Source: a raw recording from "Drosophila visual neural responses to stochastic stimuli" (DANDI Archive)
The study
The authors image neurons of the motion-detection circuit in the optic lobe of living fruit flies during visual stimulation, and alter ion channel expression in single cell types to ask how input timing relates to the speed tuning of motion detection. T4 (light edges) and T5 (dark edges) are direction-selective cells.

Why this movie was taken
It is one of many recordings across genotypes, not chosen for what it shows, and may be uneventful. By its label (T4T5_GC6f_TNT) it is a genetic control: a female with the tetanus toxin transgene but no target cell type. T4 and T5 carry GCaMP6f, brighter as calcium rises; two-photon imaging, 930 nm. Left panel: fluorescence, fixed contrast. Right panel: change from each pixel's 25th percentile in this clip (dF/F), black -32.4% to white +438.7%. The clip covers 0 to 59.69 s in 195 frames, each averaging 4 raw frames (780 of 12762), so fast changes are blurred. Times assume 13 Hz; a header says 3 Hz, taken as an error. Frames appear already motion-corrected: black margins and jumps can be artefacts. Stripes or uniform flicker are probably stray stimulus light. The stimulus during the clip and the scale are not recorded; orientation is uncertain.

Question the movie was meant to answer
Where and when, if at all, does calcium change in T4 and T5 neurons of this control fly during the visual session?

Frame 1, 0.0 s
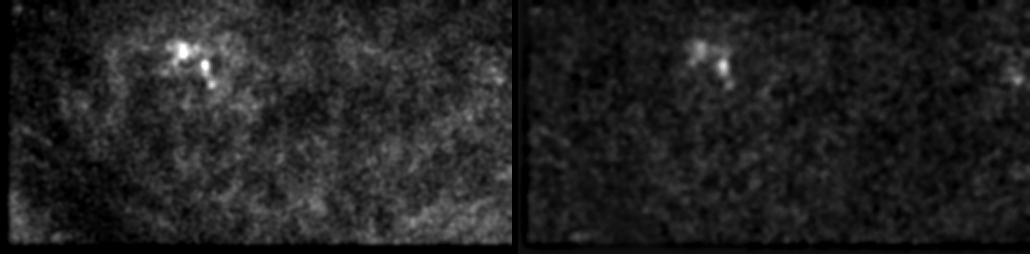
T4 and T5 neurons turn local brightness changes into direction-selective signals. In other work, T4 dendrites in the medulla collect light-edge input and T5 dendrites in the lobula collect dark-edge input, each combining fast and delayed signals from neighbouring points in visual space. Their axons end in four lobula plate layers, one per preferred direction, so moving patterns drive calcium into retinotopically placed terminals. Here GCaMP6f reports that calcium. Because no cell type drives the tetanus toxin transgene, synaptic release upstream should be intact, and the recording probes how the unsilenced circuit behaves.

At the start, most of the neuropil is near resting calcium: the fluorescence is dim and grainy, and the dF/F is almost flat, including in the enlarged region. A tight cluster of two or three spots is the exception, bright in fluorescence and also above its own baseline, so calcium is raised there now. The brightest spot shows a smaller relative rise than its neighbour, so it probably also has a higher baseline. A weaker spot lies at the far edge of the neuropil. These are probably axon terminals or short neurites of a few cells, active either spontaneously or because a stimulus crosses their small receptive fields; one frame cannot distinguish these.

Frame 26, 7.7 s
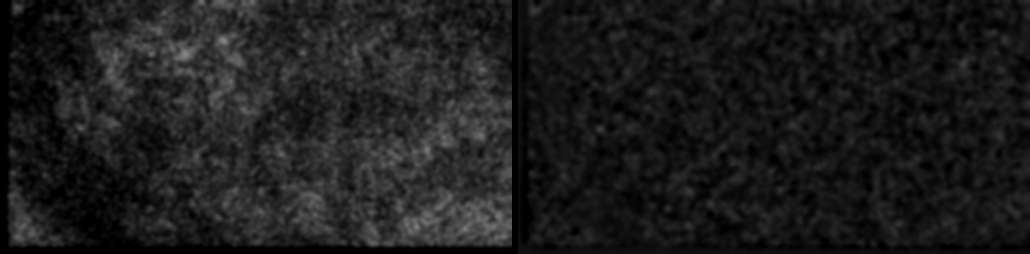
The first active terminals fall back within about 0.6 s, and over these seconds T4 and T5 activity stays sparse and local. The opening cluster drops from about 150% above its baseline to rest by 0.6 s, compatible with calcium influx ending, extrusion and buffering clearing the ion, and GCaMP6f releasing it. As it goes, a pair of spots beside the dim region becomes mildly active (about 60% at 0.6 to 0.9 s), so the first signal may be the tail of a response moving from one set of cells to the next.

A third site, deep in the opposite part of the neuropil, rises at 0.6 s, fluctuates around 45 to 80% until about 4.3 s with thin branches beside it at 2.5 s, and is nearly lost by 5.8 s. This is probably one neurite or a few terminals active for some seconds, either driven repeatedly or spontaneously. The far-edge signal also fades.

By 7.7 s no local site stands out. The whole neuropil has also drifted down by about 15 percentage points of dF/F since the start. That could be slow calcium recovery, adaptation, bleaching or falling stray light, and the frames do not separate these. Since the brightest earlier spot now barely exceeds its neighbours, my suggestion that it had a notably high baseline gains little support.

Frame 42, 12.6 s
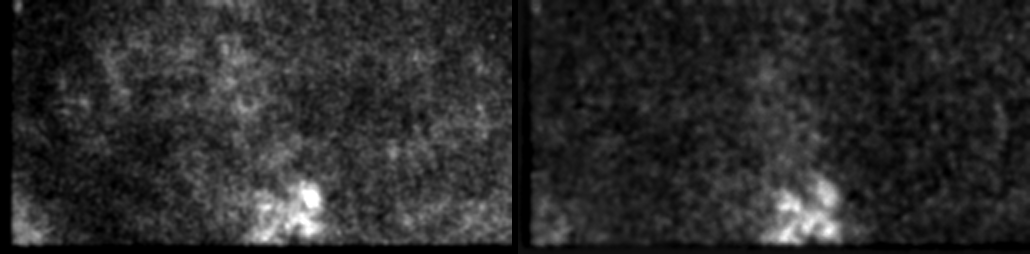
T4 and T5 neurons now activate strongly in successive groups, in contrast to the sparse activity before. From about 8 s the whole neuropil rises by some 10 to 15 percentage points of dF/F, with weak local rises near the far margin, then further inward, and in oblique fibres in one corner. At 11.1 s a few terminals beside the dim region light up with a thin process. By 11.7 s a narrow oblique band of neurites bordering that region is strongly active, and by 12.6 s it has dimmed while a compact cluster further along reaches about three times its baseline. A faint column of raised calcium lies beyond it. At 12.0 to 12.3 s a patch in the corner on the other side of the dim region flares and fades as the sweep passes nearby, perhaps a second retinotopic region seeing the same feature.

Each group fades within about a second as the next rises, so different cells are probably activated in turn, rather than calcium spreading through one cell. An edge crossing neighbouring receptive fields would give this order in a retinotopic map. Visual drive is well supported, because three other genetic control flies imaged from the start of their sessions also respond at about 11 to 13.5 s. The light background in the dimmest tissue rises from 8 s too, probably as the screen brightens. A moving light edge, and so T4, is the likeliest reading, though no stimulus record confirms it.

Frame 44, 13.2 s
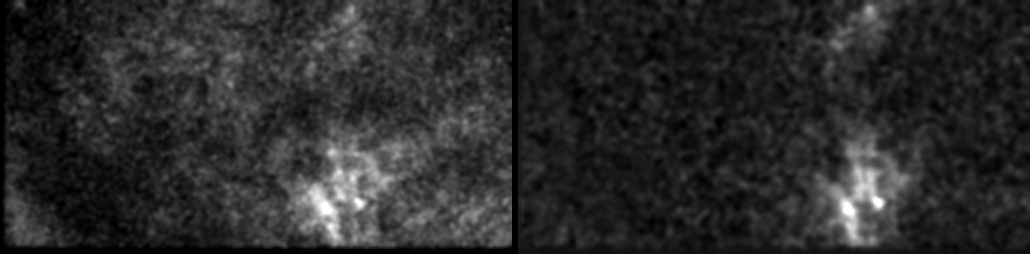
T4 and T5 neurons keep activating in sequence, and the active zone moves on along the neuropil in the same direction as before. The terminals bright at 12.6 s give way by 12.9 s to a compact group just ahead, with faintly active curved neurites behind it. By 13.2 s the leading group reaches deeper into the neuropil as branched processes with two very bright points, probably boutons or closely packed neurites, while the first cells are near baseline. The advance far exceeds the small tissue shift, so it is not motion.

A second, weaker group appears near the opposite margin at 12.9 s and also advances by 13.2 s, roughly keeping pace with the first across mostly quiet tissue. Two regions swept together strengthen the case for a moving visual feature crossing matched retinotopic positions, perhaps in separate layers or in dendrites and axon terminals. The frames cannot distinguish these.

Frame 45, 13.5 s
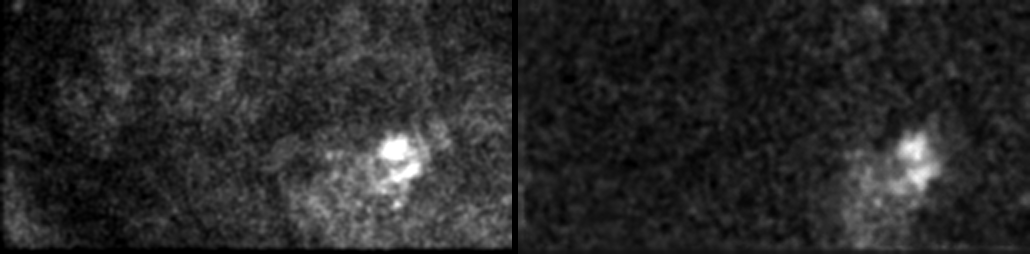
The active zone of T4 and T5 neurons has stepped forward again, and calcium is now concentrated in a compact, two-lobed cluster ahead of the branched processes. The two very bright points behind it have lost most of their signal within about 0.3 s, leaving a diffuse, moderately raised patch. That patch is probably the tail of the earlier response, as calcium is cleared and GCaMP6f releases it, perhaps with weak continuing input. The new cluster differs in shape from the old points and the surrounding tissue stays roughly in place, so recruitment of further cells explains the step better than tissue movement.

The second group near the opposite margin has faded to a faint spot. It therefore no longer keeps pace with the first, which weakens my case for two matched retinotopic regions swept together. Its cells may have been driven only briefly, or their continuation may lie outside the imaged plane. A moving visual feature still fits the main sequence, without proving it.

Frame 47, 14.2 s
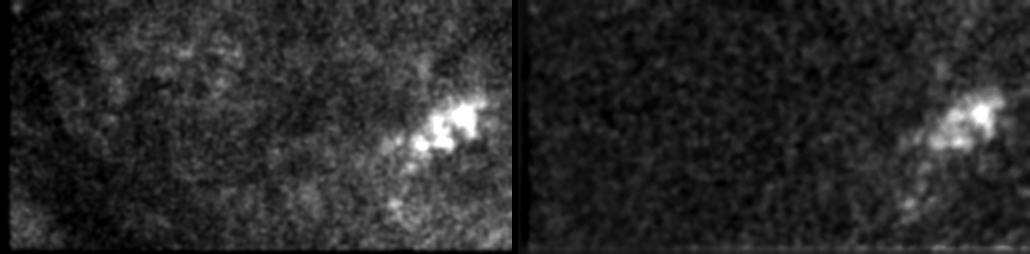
T4 and T5 neurons continue to be recruited along the same path, and the active zone now spans an oblique row of terminals or short neurites instead of one compact cluster. At 13.8 s several bright points light up together ahead of the two-lobed group, joined to a thin process trailing back from it. By 14.2 s the rear points and most of that process have dimmed to faint beads, while the leading end is brightest. The thin process is probably a neurite of some of these cells. The diffuse patch left behind at 13.5 s has largely cleared, as expected if it was a decaying response.

Near the opposite margin, a weak, narrow streak appears at 13.8 s, ahead of the spot seen at 13.5 s, then fades. I was therefore too quick to say the second group no longer keeps pace: it advances again, though intermittently, partly restoring the case for matched retinotopic regions. Both advances exceed the slight tissue shift.

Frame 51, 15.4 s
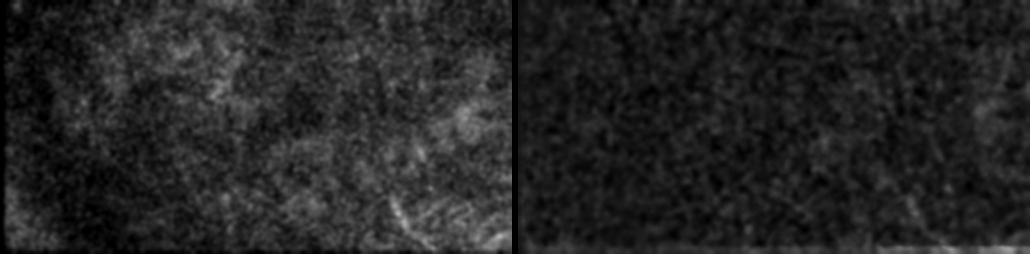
The sweep of T4 and T5 activity ends here: the last recruited cells return toward rest and no group ahead of them takes over. By 14.5 s the trailing terminals of the oblique row have lost most of their signal, leaving a bright point with short branches at the leading end. That site then fades in place, to a diffuse patch at 14.8 s and close to baseline by 15.4 s. A decline over several tenths of a second fits calcium clearance and GCaMP6f unbinding after input stops. The faint second group also disappears. The feature may have stopped, vanished or moved to receptive fields of cells outside the image, since the last site lies near its edge.

A thin neurite in the corner behind the row stays raised, at about 80% dF/F at 14.8 s and 50% at 15.4 s. It runs from where the row was most active, so it may be a process of those cells still clearing calcium. The tissue itself holds its place to about a pixel, although a small change of depth cannot be excluded for so fine a structure.

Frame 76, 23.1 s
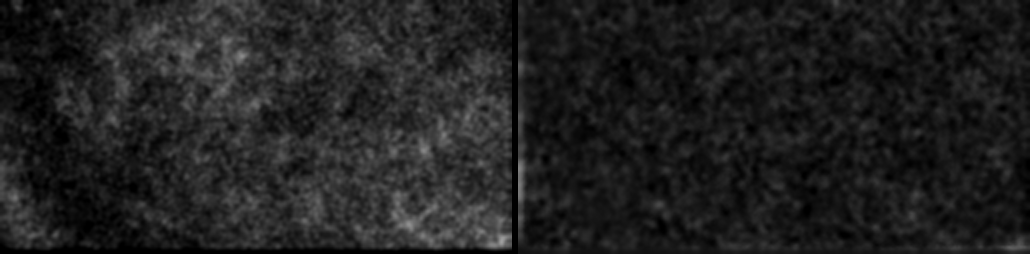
T4 and T5 neurons stay close to resting calcium for nearly eight seconds after the sweep, with no second wave and little lingering activity along its path. The local dF/F pattern is almost flat, while the neuropil as a whole settles by about 10 percentage points. The earlier response therefore did not leave these cells in a prolonged high-calcium state. The light background in the dimmest tissue stays raised until about 20 s and then begins to fall, so the screen was probably still bright for much of the pause. Silence under a bright scene fits other work, in which control T4 and T5 cells hardly respond to full-field light or dark flashes (PMC13211874) and need motion instead.

The one possible exception is a short, curved process near the dim region, faintly raised at 19.1 s and absent from the neighbouring samples. It may be one neurite briefly active or passing through focus. The thin corner neurite stays weakly raised, near 40%, to about 18 s and then fades. Residual calcium or a slight drift in depth could each explain so slow a decline.

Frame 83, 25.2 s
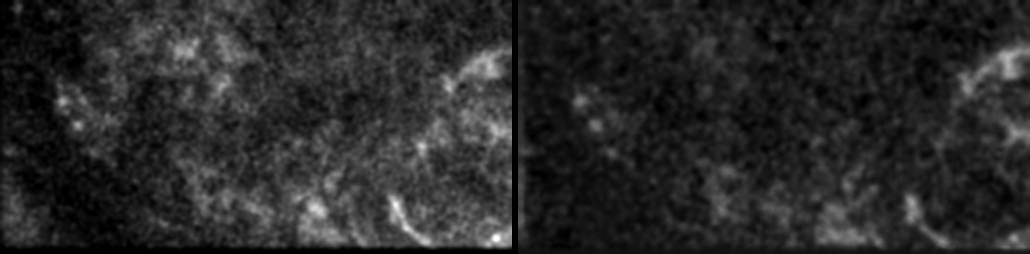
A second sweep of T4 and T5 activity crosses the neuropil, again starting in the band beside the dim region. Calcium is barely raised there at 23.4 s, then climbs within about 0.3 s to a bright point with branched neurites. By 24.0 s that response is fading behind a branched process ahead, and from 24.6 to 25.2 s weaker terminals are recruited still further along. A fainter group near the opposite margin appears at 23.7 s and shifts forward by 24.3 s, as in the first sweep. The path is the same curved band as before, but the responses so far are about half as strong.

Curved neurites near the far margin brighten from 24.0 s, ahead of the main front, to over 200% dF/F, together with the corner neurite. Familiar baseline structure elsewhere keeps its place and form, so raised calcium is the better explanation than altered focus.

This time the light background is falling, after rising with the first sweep, and three other control flies respond again in the same window. A dark edge moving in the same direction, driving T5, is the likeliest cause. The fine pattern of lit terminals also differs from the first sweep, as expected if different cells respond, though the stimulus record is missing.

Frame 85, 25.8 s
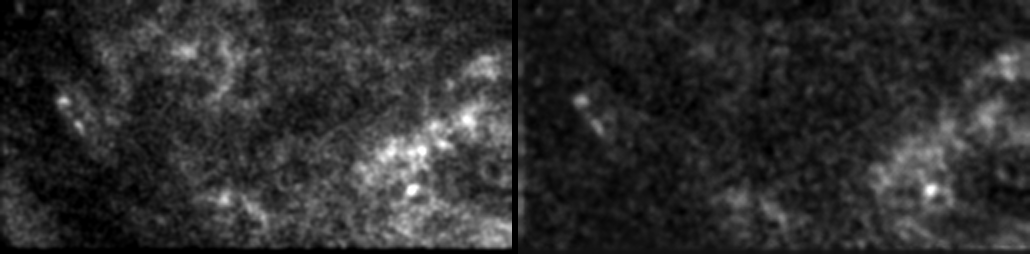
The second sweep of T4 and T5 activity goes on toward the far margin. Weak terminals near the corner are active at 25.2 s, a forked group beside the corner neurite at 25.5 s, and by 25.8 s a broad oblique row of granular terminals with one very bright point, probably a bouton or a neurite seen end-on. The row lies where the first sweep ended at 13.8 to 14.2 s, and its terminals rise by about 150% in the order expected along that path. Tissue off the row keeps its place and pattern, so newly driven cells explain the change of shape better than a movement in depth. The corner neurite seems to vanish among these brighter neighbours, and the curved neurites near the margin begin to fade.

The advance is slower and broader than in the first sweep, with the light background still falling, which suits a dark edge and T5 cells.

Behind the front, faint groups and a pair of spots beside the dim region persist. The pair had dropped to about 40% at 24.3 s and has climbed again to over 100%, so those neurites are receiving renewed or prolonged drive after the feature passed, not merely decaying.

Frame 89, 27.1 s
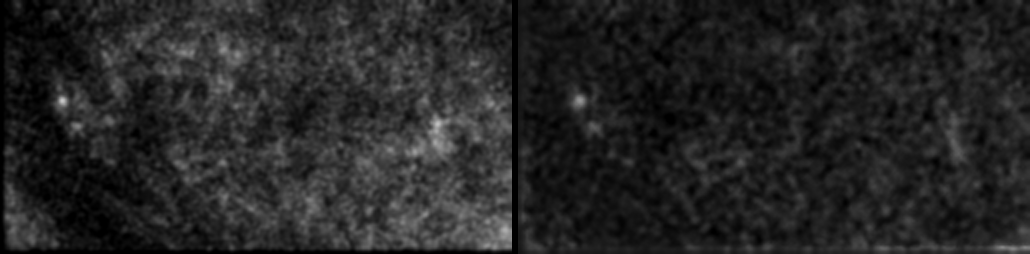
The second sweep reaches its end and the T4 and T5 cells near the far margin return toward rest. The oblique row thins from 26.2 s as its rear terminals fade first, and the last strong site, within the row, peaks at about 200% dF/F at 26.5 s before falling over the next 0.6 s. The whole sweep has taken about three seconds, like the first, and ends close to the same place. Decline in place over tenths of a second is what calcium clearance and GCaMP6f unbinding would produce once input stops. The very bright point becomes a short thin process before disappearing, perhaps as the signal of a bouton gives way to that of its neurite.

Beside the dim region, the paired spots hold their positions at about 60 to 150% while the row dissolves, and only at 27.1 s does one weaken clearly. One or two T4 or T5 neurites there therefore stay active for over two seconds after the front has passed. Such a tail is longer than GCaMP6f decay alone should allow, so continuing input is probable. No new sweep follows.

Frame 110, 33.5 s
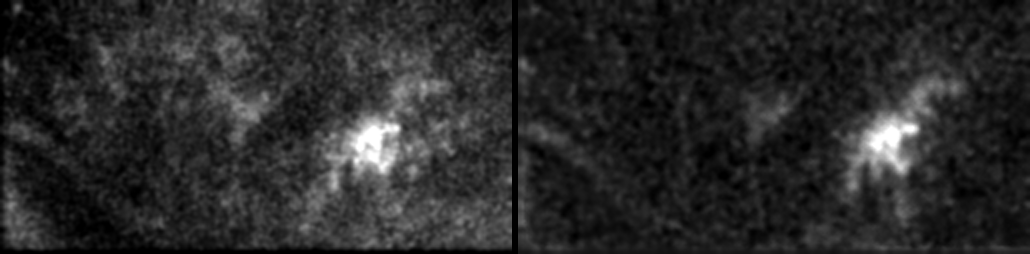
T4 and T5 neurons activate strongly again after about four quiet seconds, and this time the response begins on the side of the neuropil away from the dim region, where both earlier sweeps started. The paired spots there are gone by 28.3 s and dF/F stays nearly flat to 31.4 s.

At 32.3 to 32.6 s a small group of terminals near the far margin rises weakly. The active zone then steps inward at 32.9 and 33.2 s, and by 33.5 s a dense branched cluster reaches several times its baseline, with a fading trail of earlier cells behind it. A weaker forked patch deeper in the neuropil rises too.

The inward advance suggests a feature moving the opposite way. The active band also lies beside, rather than on, the band used by both earlier sweeps, displaced by roughly a tenth of the imaged width. In other work, T4 and T5 subtypes with opposite horizontal preferences end in neighbouring lobula plate layers (PMC5582866), so a second subtype in the adjacent layer is probably responding. The light background rises again from 32 s, as in the first sweep, favouring a light edge and T4. The curved process near the dim region rises as well; it was active at the start of the first sweep, so calcium is likelier than focus.

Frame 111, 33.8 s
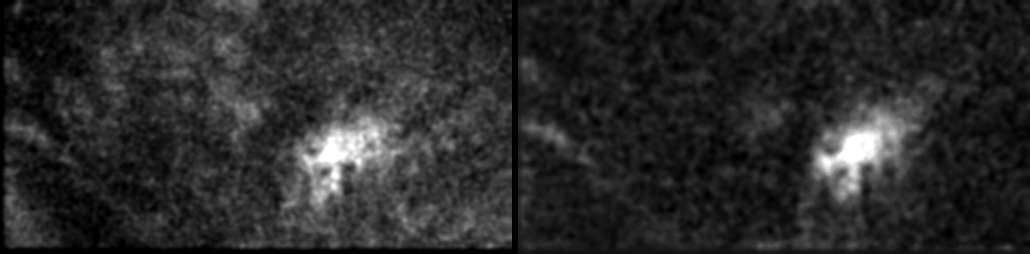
T4 and T5 neurons continue to be recruited inward, toward the side where the earlier sweeps began. In 0.3 s the dense cluster's outer boutons and the trail back to the far margin have mostly faded to a faint haze, while its inner part stays saturated and joins a new bright point and branched, beaded neurites ahead. The remnant of the deeper forked patch stays in place, so tissue movement does not explain the advance. Cells entered earlier are probably clearing calcium as their neighbours receive input.

A further position in the same order strengthens the case for a feature moving in another direction. The active cells still keep to the displaced band, so a different direction subtype in a neighbouring layer remains the best reading, although layers are not marked here. The forked patch fades without advancing, so it gives little support to a second retinotopic region here. The curved process by the dim region brightens to about 80% dF/F as the sweep continues, which suggests active input there more than a change of focus.

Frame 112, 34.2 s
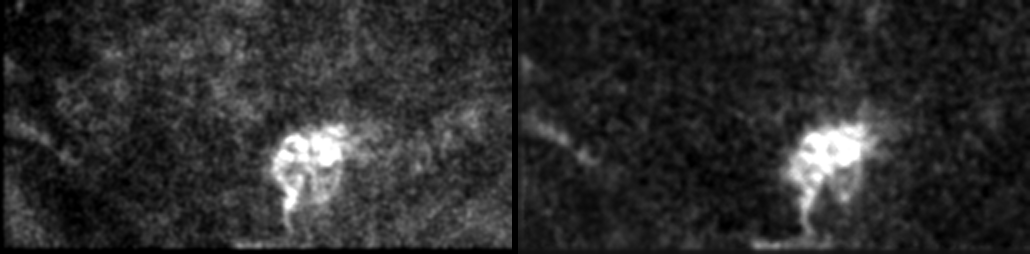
T4 and T5 recruitment takes another step inward, and the newly active cells now include a thin process running from the cluster to the tissue margin. In 0.3 s the outer half of the dense cluster falls to a faint haze while its inner side fills with saturated, rounded boutons around small, dimmer gaps. The earlier downward branch dims roughly in place to a faint loop ending in one bead, as a brighter neurite beside it lights up. This handover between neighbours fits different cells being driven in turn better than one arbor moving.

The new process narrows away from the boutons, so it is probably the neurite linking an active arbor to the rest of its cell, with calcium raised along it by depolarisation or spread from the terminals. A bright strip at the margin near its end could be more active neurites or an alignment edge effect. The forked patch has fallen to about half its peak dF/F and only a faint streak appears toward the opposite margin, so any second region is weak in this sweep. The curved process by the dim region keeps brightening.

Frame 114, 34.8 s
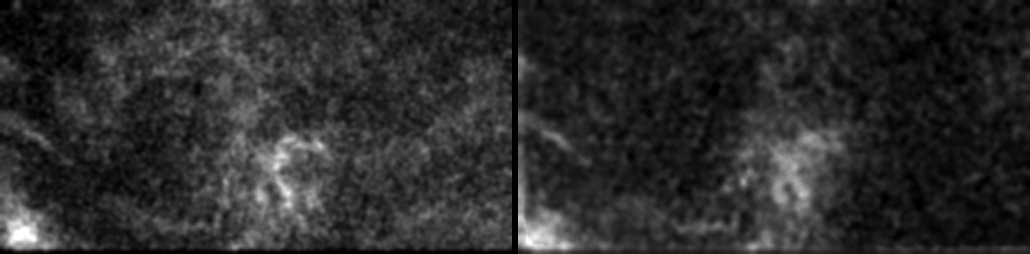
The inward sweep of T4 and T5 activity leaves the imaged cluster and weakens. By 34.5 s the outer boutons have faded and calcium is concentrated in a curved band of joined boutons on the inner side, beside a faint new loop. By 34.8 s this band has dropped to a thin hook of the same outline, as expected if input stops and GCaMP6f releases calcium, while a diffuse signal of about 120% dF/F appears just inward of it. The front is therefore still advancing, with fewer or less strongly driven cells in the plane. The thin process to the margin fades too.

At 34.8 s a compact site flares to over 200% in the corner on the other side of the dim region, with a faint beaded process between it and the cluster. The same corner flared at 12.0 to 12.3 s, when the first sweep was crossing the same stretch of the neuropil in the opposite direction. That match makes calcium in a second retinotopic region, perhaps a separate layer or dendritic neuropil, likelier than a structure passing through focus. The jump from the cluster to the corner is then no leap of the wave, but two regions viewing one place.

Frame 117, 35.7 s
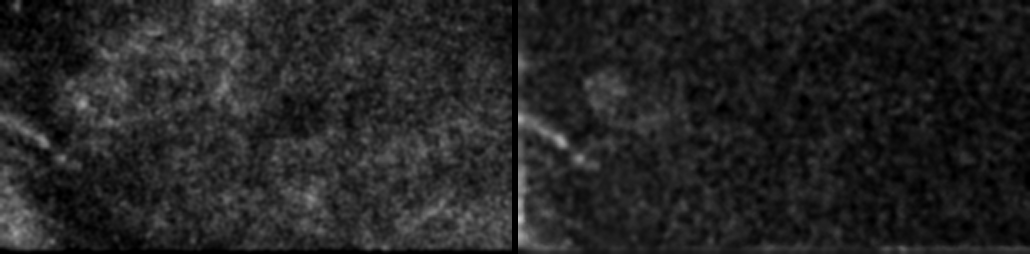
The inward sweep of T4 and T5 activity continues, more weakly, to the tissue beside the dim region. By 35.1 s the hooked cluster is only a haze, while a diffuse patch of terminals just inward of it has risen. By 35.4 s that patch is fading and a fainter one lies ahead, and by 35.7 s a small rounded group near the dim region is mildly raised while the tissue behind it is back near baseline. The active zone has thus crossed the neuropil to roughly where the earlier sweeps began, in a little over three seconds, which confirms the reversed order. The later cells may be driven less strongly, or lie partly out of plane.

The corner site beyond the dim region peaks at about 320% dF/F at 35.1 s and falls to 70% by 35.7 s, rising and fading while the front passes the matching place, as it did in the first sweep. A brief calcium response fits this better than a change of depth. The curved process dims and then returns sharp, so a small movement may add to its changing look.

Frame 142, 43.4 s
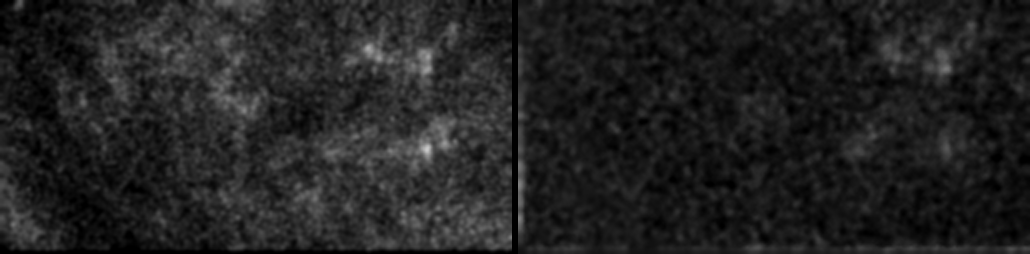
T4 and T5 neurons return to rest after the inward sweep, then a group on the far-margin side becomes moderately active for about five seconds without sweeping across the neuropil. The last patch beside the dim region is gone by 36.9 s and dF/F stays almost flat to 38.2 s. The curved process also vanishes.

One site begins to rise at 38.8 s and a second at 39.4 s. They do not hold steady: the second reaches 125% dF/F at 39.7 s, sinks to under 30% at 41.8 s just as the first peaks near 190%, and rises again to 175% at 42.5 s. A faint branched haze links them around 41 s. Both are weaker by 43.4 s, with faint patches further inward.

Such alternating, stationary activity probably reflects repeated drive to a few neighbouring cells or spontaneous firing. The light background stays raised and level through this period, as it would for a bright screen without a new edge, and one other control fly also has long-lasting local activity in the same window. Fine stimulus detail that the background cannot show, such as a slow or repeating pattern, remains possible. The linking haze suggests connected neurites or neighbouring arbors, and its changing form leaves a depth contribution possible.

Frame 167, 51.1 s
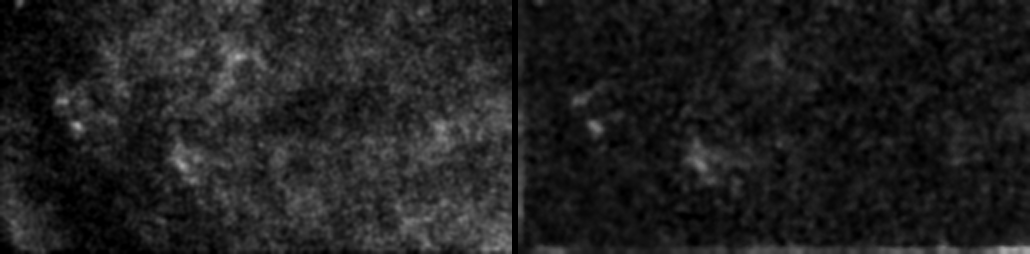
T4 and T5 neurons make a fourth sweep, again inward, after the stationary far-margin group falls to rest by 44.6 s. At 45.2 s terminals and thin neurites near the far margin light up at about 240% dF/F. Activity then steps inward through an oblique group at 45.8 s and a weak haze at 46.5 s, a branched process at 46.8 s and two groups at 47.1 s. By 47.4 s a compact, two-lobed cluster is raised about 350%, and by 47.7 s an arched set of neurites near the opposite margin is strongest. The front thus crosses most of the neuropil in about three seconds, along the displaced band of the third sweep, and the paired groups favour one feature driving two matched regions.

The light background falls during this sweep, as in the second, and other control flies respond at 46 to 48 s too. A dark edge moving opposite to the earlier one, driving T5, is the likeliest cause.

After the front has passed, the compact cluster stays above 100% to 51.1 s, and two spots beside the dim region rise from 48.9 s to about 150% at 50.5 s. These are the places of the pair that lingered after the second sweep. Both outlast GCaMP6f decay, so weak continuing or renewed input is probable.

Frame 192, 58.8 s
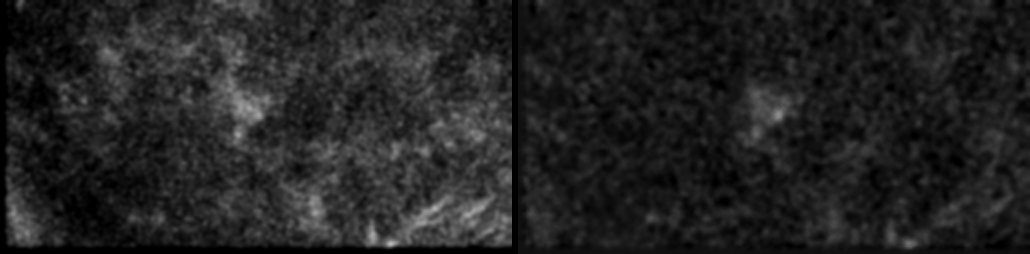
T4 and T5 neurons fall quiet, then a moderate, largely stationary response appears. The compact cluster drops from about 120% to 40% dF/F by 51.7 s but stays weakly raised, at 40 to 75%, until about 56.3 s, and the paired spots beside the dim region fade by 55 s. A few of these neurites therefore keep receiving weak input long after the sweep.

At 57.2 to 57.8 s a rounded patch near the far margin rises mildly, and from 58.2 s a separate forked group well inward becomes active and stays at about 110% to 58.8 s, with no group lit between them. The light background begins to rise again at 57 s. The same two places responded weakly in the same order at 8.0 to 11.1 s, when the background also rose, so this looks more like a repeat of that early light response than another inward sweep. The image slips sideways at 57.5 to 57.8 s, so the patch's shape is uncertain at that moment, while the forked group outlasts the slip. The fibres in the corner rise in both periods as well, perhaps through light-driven calcium, although altered depth is not excluded.

